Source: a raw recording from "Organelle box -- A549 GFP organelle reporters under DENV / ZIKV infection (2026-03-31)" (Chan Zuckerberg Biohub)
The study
Live A549 human lung adenocarcinoma cells, each well carrying one GFP-tagged organelle marker, were imaged in 3D every 6 h on a spinning-disk confocal, either uninfected (two wells) or with Dengue or Zika virus. With this marker there are 17 uninfected fields (wells A3, B3), 9 Dengue (C3) and 9 Zika (D3).

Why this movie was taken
It is one uninfected control field, from well A3, for comparison with infected wells; it was not chosen for any event. Left panel: GFP-tagged EEA1, a marker for early endosomes, as a maximum projection that may not span the whole cell depth, reduced in size, gamma 0.7, fixed contrast; the brightest parts can saturate. Right panel: label-free phase of the same field, one plane. Machine-predicted nucleus and membrane channels are not shown. Scale 0.352 µm per pixel. Only 4 frames, at 0, 6, 12 and 18 h after the first; cells can move, divide or detach unseen between them. No added correction for bleaching, drift or focus. Fields of one well may overlap and are not independent replicates.

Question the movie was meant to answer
Without virus, what do the EEA1 signal (amount, distribution) and the cells' shape, number and position look like over 18 h, and does anything change?

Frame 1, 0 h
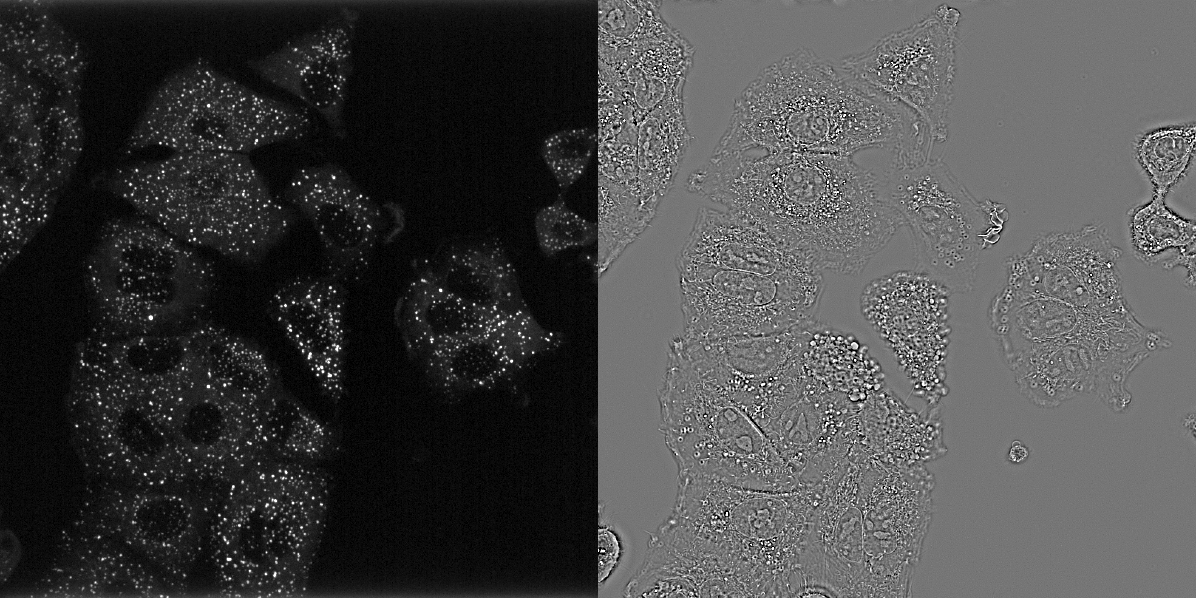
These A549 cells, a lung epithelial line, continually take up membrane and fluid into early endosomes, the sorting stations that send cargo back to the surface or on toward lysosomes. EEA1 is known to bind endosomes through Rab5-GTP and the lipid PI3P, where it tethers vesicles for fusion; the unbound protein stays in the cytosol. Dengue and Zika enter cells by endocytosis, so this uninfected field shows how far the compartment and the cells vary over 18 h without virus.

At the start, most cells are well spread and adherent, in islands separated by bare substrate. EEA1 marks many separate puncta throughout the cytoplasm over a faint, probably cytosolic haze, and nuclei appear as dim areas; puncta over them probably lie above or below in the projection. This fits a dispersed early endosome population, with no general collapse around the nucleus. Cells already differ: a compact, tapered cell beside the main island has crowded, bright puncta and is packed with granules in phase, whereas a neighbour full of round vesicles in phase has no matching EEA1-bright rings, so those vesicles are probably mostly not early endosomes. Two small cells joined by a narrow neck may be recent daughters, but their division was not seen.

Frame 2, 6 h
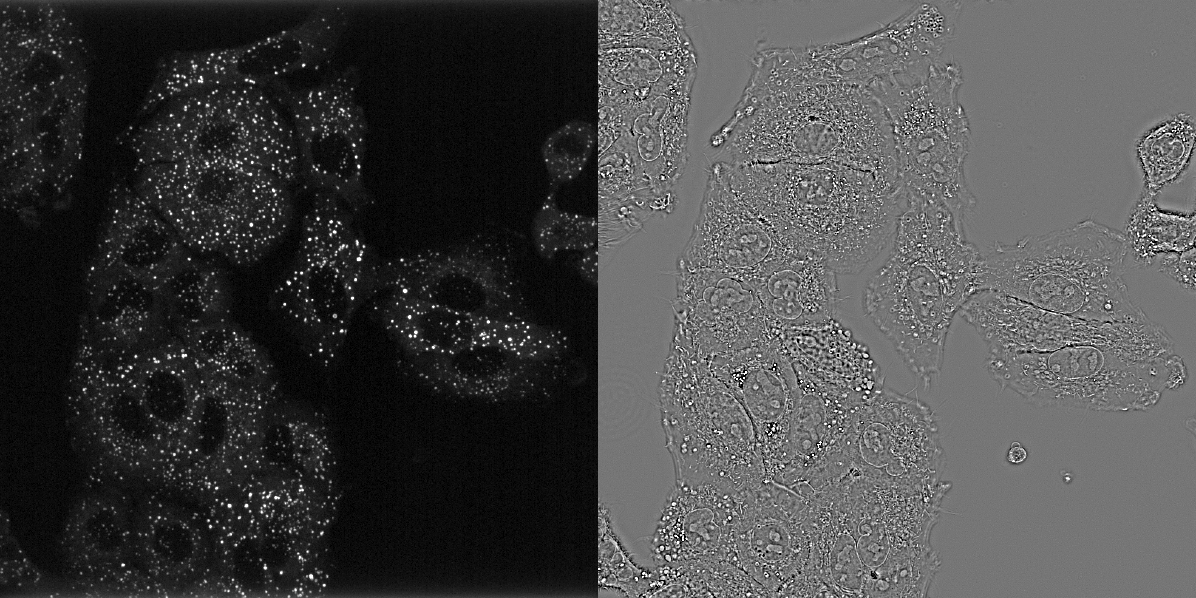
The cells keep crawling and respreading while most of their early endosomes stay dispersed. The clearest change is in the compact, tapered cell, probably the same one: it has flattened over roughly half again its former area, its dense phase granules have thinned out to show a nucleus, and its EEA1 puncta, still bright and about as many as before (roughly 80), now lie farther apart around that nucleus. The earlier crowding therefore probably came largely from its contracted, thick shape, so it was a reversible state rather than a dying cell. It now touches the small island beside it, whose cells have elongated.

The two large neighbours have packed into a shared rounded outline, and the cell above them appears to have stretched along their edge. Endosomes are not uniformly scattered in every cell: just below, two neighbours with lobed nuclei hold a patch of fine puncta beside the nucleus, probably near the microtubule-organising centre. Three nuclei now lie where two lay side by side at 0 h, so a cell probably divided unseen, though a neighbour moving in would look the same. The vesicle-filled cell persists, still without matching EEA1 rings. The two small cells keep their narrow neck after 6 h, which weakens the recent-daughter reading, since the bridge between HeLa daughters is cut in about an hour [PMC10390626].

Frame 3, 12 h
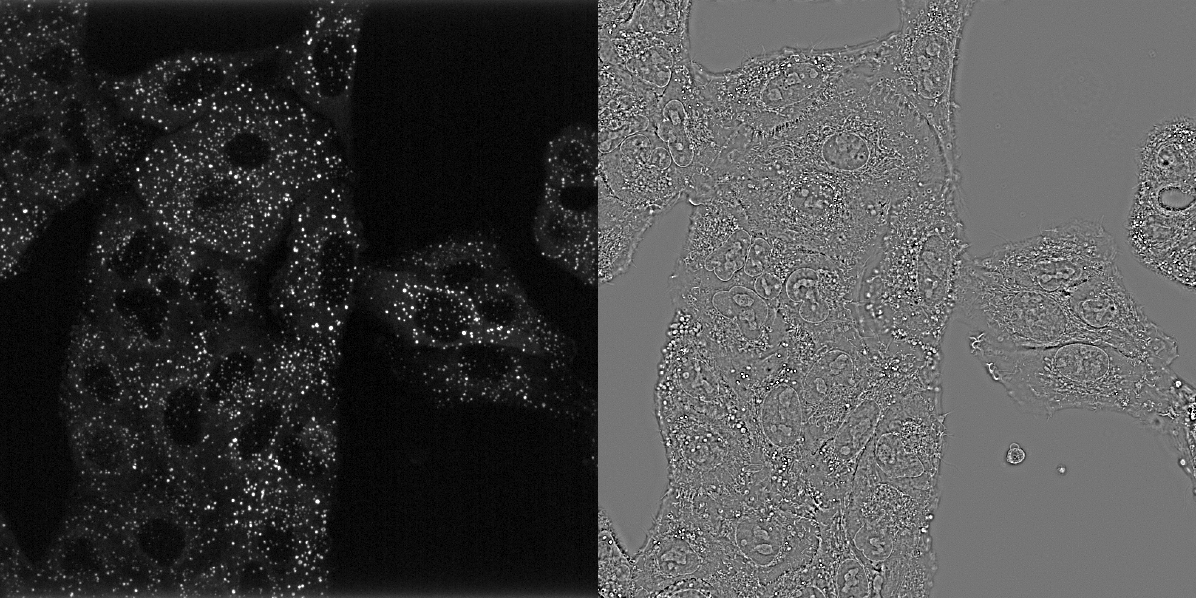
The islands are merging while early endosomes stay mostly dispersed: cells at the facing edges have spread across the bare gap, joining the left island to the main one. The formerly tapered cell now appears elongated along the main island's edge, its bright EEA1 puncta still scattered and phase granules again dense beside its nucleus. The thin edge of the small island still reaches it, so that island is now linked to the main one. Crawling and cell-cell adhesion probably drive this closure. In the upper large cell, puncta no longer overlie the nucleus, probably because it flattened, though endosomes could also have moved aside.

The two small cells have lost their narrow neck and lie within one compact outline, but a bare gap without EEA1 still separates their facing sides, so broadened contact seems likelier than fusion or failed division. The small island now shows four nuclei rather than three; two lie side by side in its upper part where one lay before, so a division there probably occurred unseen. The vesicle-filled cell is no longer recognisable at its old site, while vesicles are prominent at the main island's margins; whether it moved or cleared them is unresolved.

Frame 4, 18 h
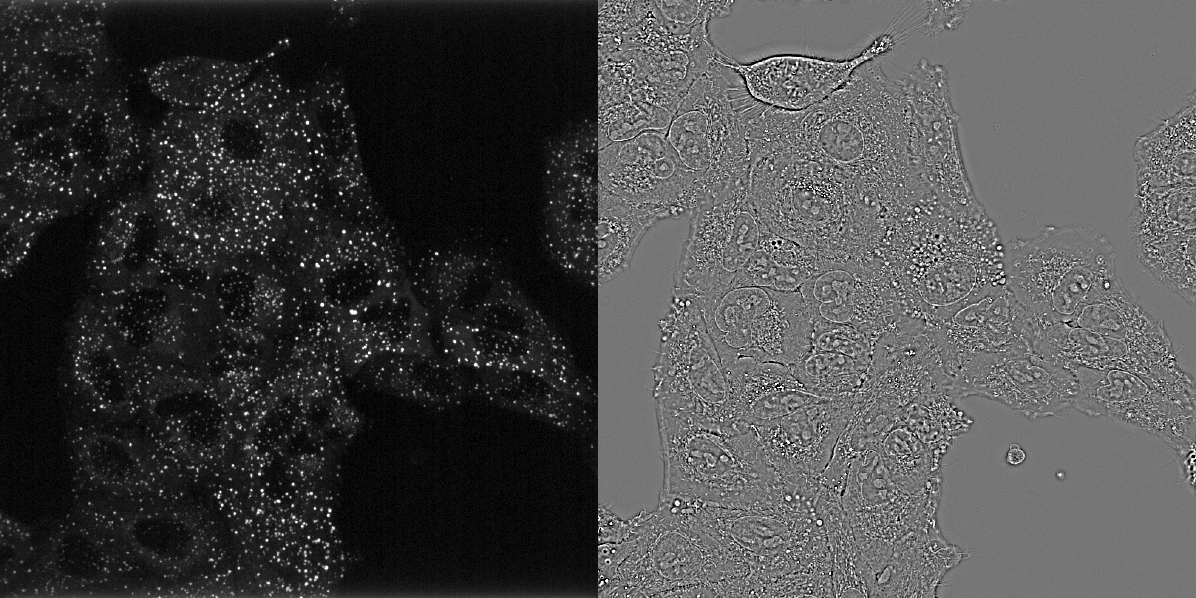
The small island's narrow link to the main one has widened into a broad contact, probably by crawling and adhesion, and early endosomes remain dispersed on both sides of it. Six nuclei now lie where the small island had four. Bright EEA1 puncta over a strong cytosolic haze, confined mainly to one cell at 12 h, now occupy two cells facing each other across a dim cleft, with haze matching that earlier cell. Below them, two dimmer cells share a seam where one similarly dim cell lay. Two unseen divisions that shared endosomes and unbound EEA1 between daughters would explain both pairs, but rearrangement of neighbours could too.

The contact at the upper edge gave way instead: the stretched cell there has contracted into a thick, phase-dense spindle with a tail and thin retraction fibres. Its haze is stronger and its puncta lie closer together than at 12 h, although the brightest are weaker, so contraction crowds endosomes here as it probably did in the tapered cell. Migration, rounding before division and stress all remain possible.

Over 18 h without virus, cells spread from about 58% to 68% of the field while the density of EEA1 puncta stayed near 6 per 100 square micrometres and mean signal within cells changed by only a few percent. Shape and contacts changed far more than endosome distribution, with no field-wide clustering or loss of EEA1.

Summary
Early endosomes receive internalised cargo and send it back to the surface or on toward lysosomes. From other work, EEA1 is recruited by Rab5-GTP and PI3P [PMC12162657] and tethers these vesicles for fusion. In these uninfected A549 cells, EEA1 puncta stayed mostly dispersed through the cytoplasm from 0 to 18 h while the cells themselves rearranged.

At 0 h, islands of spread cells were separated by bare substrate, and one compact, granular cell had crowded, bright puncta. By 6 h, probably the same cell had flattened and about the same number of puncta lay over a larger area, so the crowding probably came from its shape. It touched the small island at 6 h; by 12 h it lined the main island, linking the two, and the left island had met the main one. By 18 h the small island's contact was broad. At the upper edge, a stretched cell contracted into a thick spindle by 18 h, and its puncta crowded. Nuclei in the small island rose from three to four by 12 h and six by 18 h, probably by division, but no division was seen.

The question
This movie answers the question largely, for one field. Punctum density stayed at about 6 per 100 square micrometres (6.1 at 0 h, 6.5 at 18 h) and mean signal within cells rose only about 3%, so EEA1 shows no clear loss or gain per cell area; more puncta were counted because cells covered more of the field, 58% rising to 68%. Puncta did not cluster more with time; they became slightly more even. Some cells nevertheless hold a patch of fine puncta beside the nucleus. Two other uninfected fields, one from each well, behaved similarly: cover grew while punctum density stayed nearly level, and mean signal changed by about 10% or less. Punctum brightness and density differ between cells, so single-cell differences alone would be weak evidence of infection. Cell shape and position clearly change: the compact cell spreads, islands merge and a spindle forms. Cell number probably rises, but nuclei were followed only in part of the field and cells cross its edge. Saturation of the brightest puncta, focus and partial depth leave small changes unresolved, and three fields do not represent all uninfected cells.

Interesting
1. Round vesicles fill the tapered cell at 0 h and a neighbouring cell at 0 and 6 h, and line island margins at 12 and 18 h, without obvious EEA1 rings. They could be lipid droplets, which A549 cells can store before lamellar bodies form in long culture [PMC5085087], or lamellar bodies, late endosomes or macropinosomes that lack EEA1. I am fairly confident of the mismatch, not of their identity. Neutral-lipid dye, LAMP1 and a dextran pulse would separate these.

2. Neighbouring cells differ in EEA1 brightness: one small-island cell stands out at 6 and 12 h, and two facing cells do at 18 h, with cytosolic haze equal to the earlier cell's and above that of their neighbours. Reporter level passed to two daughters would fit; endosome fusion state alone would not readily explain the shared haze. Confidence is high for the difference, moderate for inheritance. Tracking lineages every few minutes, with endogenous EEA1 and Rab5 staining, would test it.

3. The two small cells lose their narrow neck between 6 and 12 h. A bare gap remains between their facing sides at 12 h, and at 18 h it has closed with a boundary line still visible between nuclei there. Broadened contact is therefore likelier than fusion or failed division, with moderate confidence, since both cells are cut by the field edge. Frequent imaging with membrane and midbody markers, or photoactivated cytosolic dye, would show whether their cytoplasm is continuous.

